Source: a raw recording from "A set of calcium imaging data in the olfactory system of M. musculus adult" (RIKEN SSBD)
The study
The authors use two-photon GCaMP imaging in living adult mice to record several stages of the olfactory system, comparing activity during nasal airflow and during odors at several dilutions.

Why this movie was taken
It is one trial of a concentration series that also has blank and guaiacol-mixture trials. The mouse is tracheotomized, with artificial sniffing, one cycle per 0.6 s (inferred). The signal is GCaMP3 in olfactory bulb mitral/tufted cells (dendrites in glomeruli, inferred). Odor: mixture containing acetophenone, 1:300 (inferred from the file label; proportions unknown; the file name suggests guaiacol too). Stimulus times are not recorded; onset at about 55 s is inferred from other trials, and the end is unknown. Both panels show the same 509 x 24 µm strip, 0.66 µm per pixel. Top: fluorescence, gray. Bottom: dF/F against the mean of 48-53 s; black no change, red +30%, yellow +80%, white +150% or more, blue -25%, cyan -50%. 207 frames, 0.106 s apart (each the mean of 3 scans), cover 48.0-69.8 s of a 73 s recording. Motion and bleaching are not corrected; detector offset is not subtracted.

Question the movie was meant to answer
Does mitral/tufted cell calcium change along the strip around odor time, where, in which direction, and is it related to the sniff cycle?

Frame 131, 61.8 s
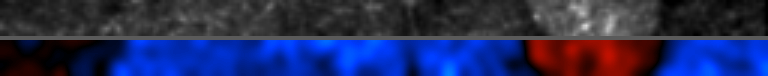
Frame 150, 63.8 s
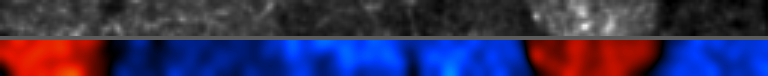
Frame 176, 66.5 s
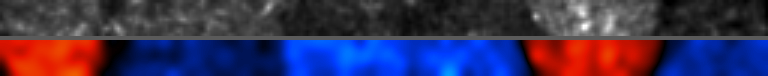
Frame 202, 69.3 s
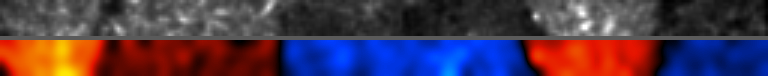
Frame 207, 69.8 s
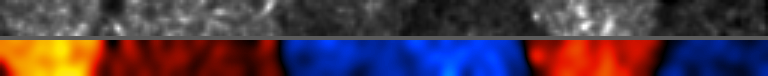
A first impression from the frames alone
The strongest responder falls to baseline during odor, then returns sniff by sniff to well above its pre-odor level and stays there. Frames and notes: this glomerulus exceeds +150%, decays to near baseline by 60.7 s, then grows in sniff-sized pulses from 62.4 s (+6, +13, +29%) to a plateau of about +30 to +69% by 67-69 s. Its pre-odor airflow rhythm was only several percent. Established: recovery from receptor adaptation alone should restore the airflow rhythm, not exceed it several-fold. Inference: the sensory neurons or the glomerulus may gain airflow sensitivity after odor, inhibition may rebound, or residual odor may act on recovering receptors. The notes say a threefold stronger dose leaves it silent at this time, so the return is not simply more leftover odor.

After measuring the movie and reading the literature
A smell unit silenced by odor returns stronger
In one mouse's olfactory bulb, the spot that responded most strongly to an odor went quiet during it, then came back sniff by sniff to well above its earlier level after the presumed end of the odor, in 2 of 4 odor trials (the two weaker stimuli), for reasons these movies cannot settle.

What cannot be tested comes first. There is no odor sensor, valve trace or sensory-axon recording, and odor offset near 61 s is inferred. The cause of the effect is therefore open; the return itself is seen in 2 of 4 odor trials of one mouse and in 0 of 1 blank.

The leftmost glomerulus responds most strongly to the acetophenone mixture at 1:300, then decays and loses nearly all its airflow rhythm by 59-62 s. From 62.4 s it returns in sniff-sized pulses: +6, +12, +29, +38, +45, +53, +65%, then 63-68% to the end, mean 49%. Rhythm amplitude is 4.1 times its pre-odor value. Clipping, three-scan averaging and sub-pixel motion cannot produce this, and the adjoining gap does not rise. After guaiacol mixture at 1:8100 it also returns, from -36% to a mean of +36%. After either mixture at 1:100 it stays silent to 69.8 s. The mixtures differ, so this is only partly a dose series.

Timing is informative. In both returns the pulses keep the airflow phase, within 6 and 11 degrees of pre-odor, no more than the blank's own 17-degree change. During odor the rhythm was 166-179 degrees away in three of four trials.

The first reader's interpretation needs correction. Longer silence after a stronger dose is what silenced, recovering input predicts, so it does not exclude leftover odor. G2 also recovers later at higher dose in both mixtures. G5 keeps a shifted phase and a raised mean to the end in three of four odor trials, including the main one, so odor-like drive can outlast offset. Part of the overshoot is also a low start: relative to G2-G4 the main trial rises from 0.69-0.81 to 1.03-1.21, against a rest of 0.96-1.01 in the guaiacol 1:8100 trial, although G6 as reference leaves a clearer excess.

Recovery plus residual drive leads (about 42%, inferred). Against it stand the airflow phase and the continued rise after guaiacol 1:8100 when G5's drive has gone. Raised airflow gain is close behind (about 30%): G2 in two trials and G6 in one show modest rhythm gains of 1.2-1.6 times at or near the airflow phase. Neighbours' inhibition alone is not sufficient, because they are as suppressed in the 1:100 trials.

The nearest paper opened is PMC13066794 on lasting off responses in mitral/tufted glomeruli. What is left as new is a silenced strongest responder returning in airflow phase. The probable source paper could not be read, and its Fig. 6/S6 may plot these traces.

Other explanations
1. Raised airflow gain or excitability after odor, about 30%. For: airflow phase kept in 2 of 2 returns; rhythm 4.1x and 1.7x; smaller gains of 1.2-1.6x at or near the airflow phase in G2 (twice) and G6 (once). Against: the mean rises too; first ratio inflated by a low baseline; G3, G4 and G6 in the main movie remain below baseline. Untested without an odor trace.

2. Rebound or release from inhibition in the bulb, about 20%. For: post-odor off responses are published for these dendrites. Against: neighbours G3, G4 and G6 are as suppressed in the 1:100 trials, yet G1 stays silent, so lost neighbour inhibition alone is not sufficient; growth takes about 7 sniffs.

3. Late valve or odor-line event, about 6%. For: no stimulus trace; end near 61 s is inferred. Against: absent in the blank; G3 and G4 stay suppressed.

4. Motion, focus or processing artefact, about 2%. Against: checks.

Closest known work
Nearest: PMC13066794 (opened, passages): awake mouse mitral/tufted glomeruli and locust projection neurons have lasting off responses anticorrelated with on responses. Same: post-odor activity in glomerular dendrites over seconds, acetophenone among the odors. Differs: here the strongest on-responder is silenced and then returns itself, in sniff phase; that paper leaves mixtures and concentration untested. Left as new: this silent-then-return sequence, in 2 of 4 trials.

PMC4585128 (opened, passages): M/T glomerular habituation after 30 s odor is mainly peripheral and lasts minutes. Same: peripheral adaptation. Differs: reduced responses, no overshoot. Cites Lecoq 2009 on peripheral adaptation at high concentration, which could not be opened.

PMC3578271 (opened, passages): transient offset responses in juxtaglomerular neurons.

PMC13116878 (opened, passages): basal glomerular activity depends on airflow; cites Iwata 2017. No post-odor return in the passages read.

PMC8059884 (opened, passages): glutamate input to M/T cells may return slowly to baseline after odor; no silent-then-return in the passages read.

Patterson 2013 (odor afterimage): not opened, seen as a citation.

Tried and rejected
- Motion, focus, duplicate frames, saturation and three-scan averaging as causes: rejected.
- First reader's argument that 1:100 silence excludes leftover odor: rejected.
- Return at G1's own odor-time phase: tested, not found; counts against the leading explanation.
- Loss of neighbour inhibition as sufficient cause: rejected by the 1:100 trials.
- My earlier statement that other glomeruli do not show the gain was too strong: G2 (twice) and G6 (once) show it modestly.
- Automatic recovery times for G1 (62.1 s main, 62.3 s Acp 1:100) discarded as threshold or slow-trend effects.
- Absolute gray levels across movies dropped: fitted gray offset differs (0.15-0.28). Neighbour-normalised levels used; they depend on the neighbour.
- G3 after Acp 1:100 returns at an odd phase (137 deg from pre-odor) below baseline (-21%); unexplained.
- Trials differ in placement (blank shifted about 7 display px; pattern correlation 0.74 in G1), which limits cross-trial levels.
- One read gave no match; two searches (24, 25) hit the limit.

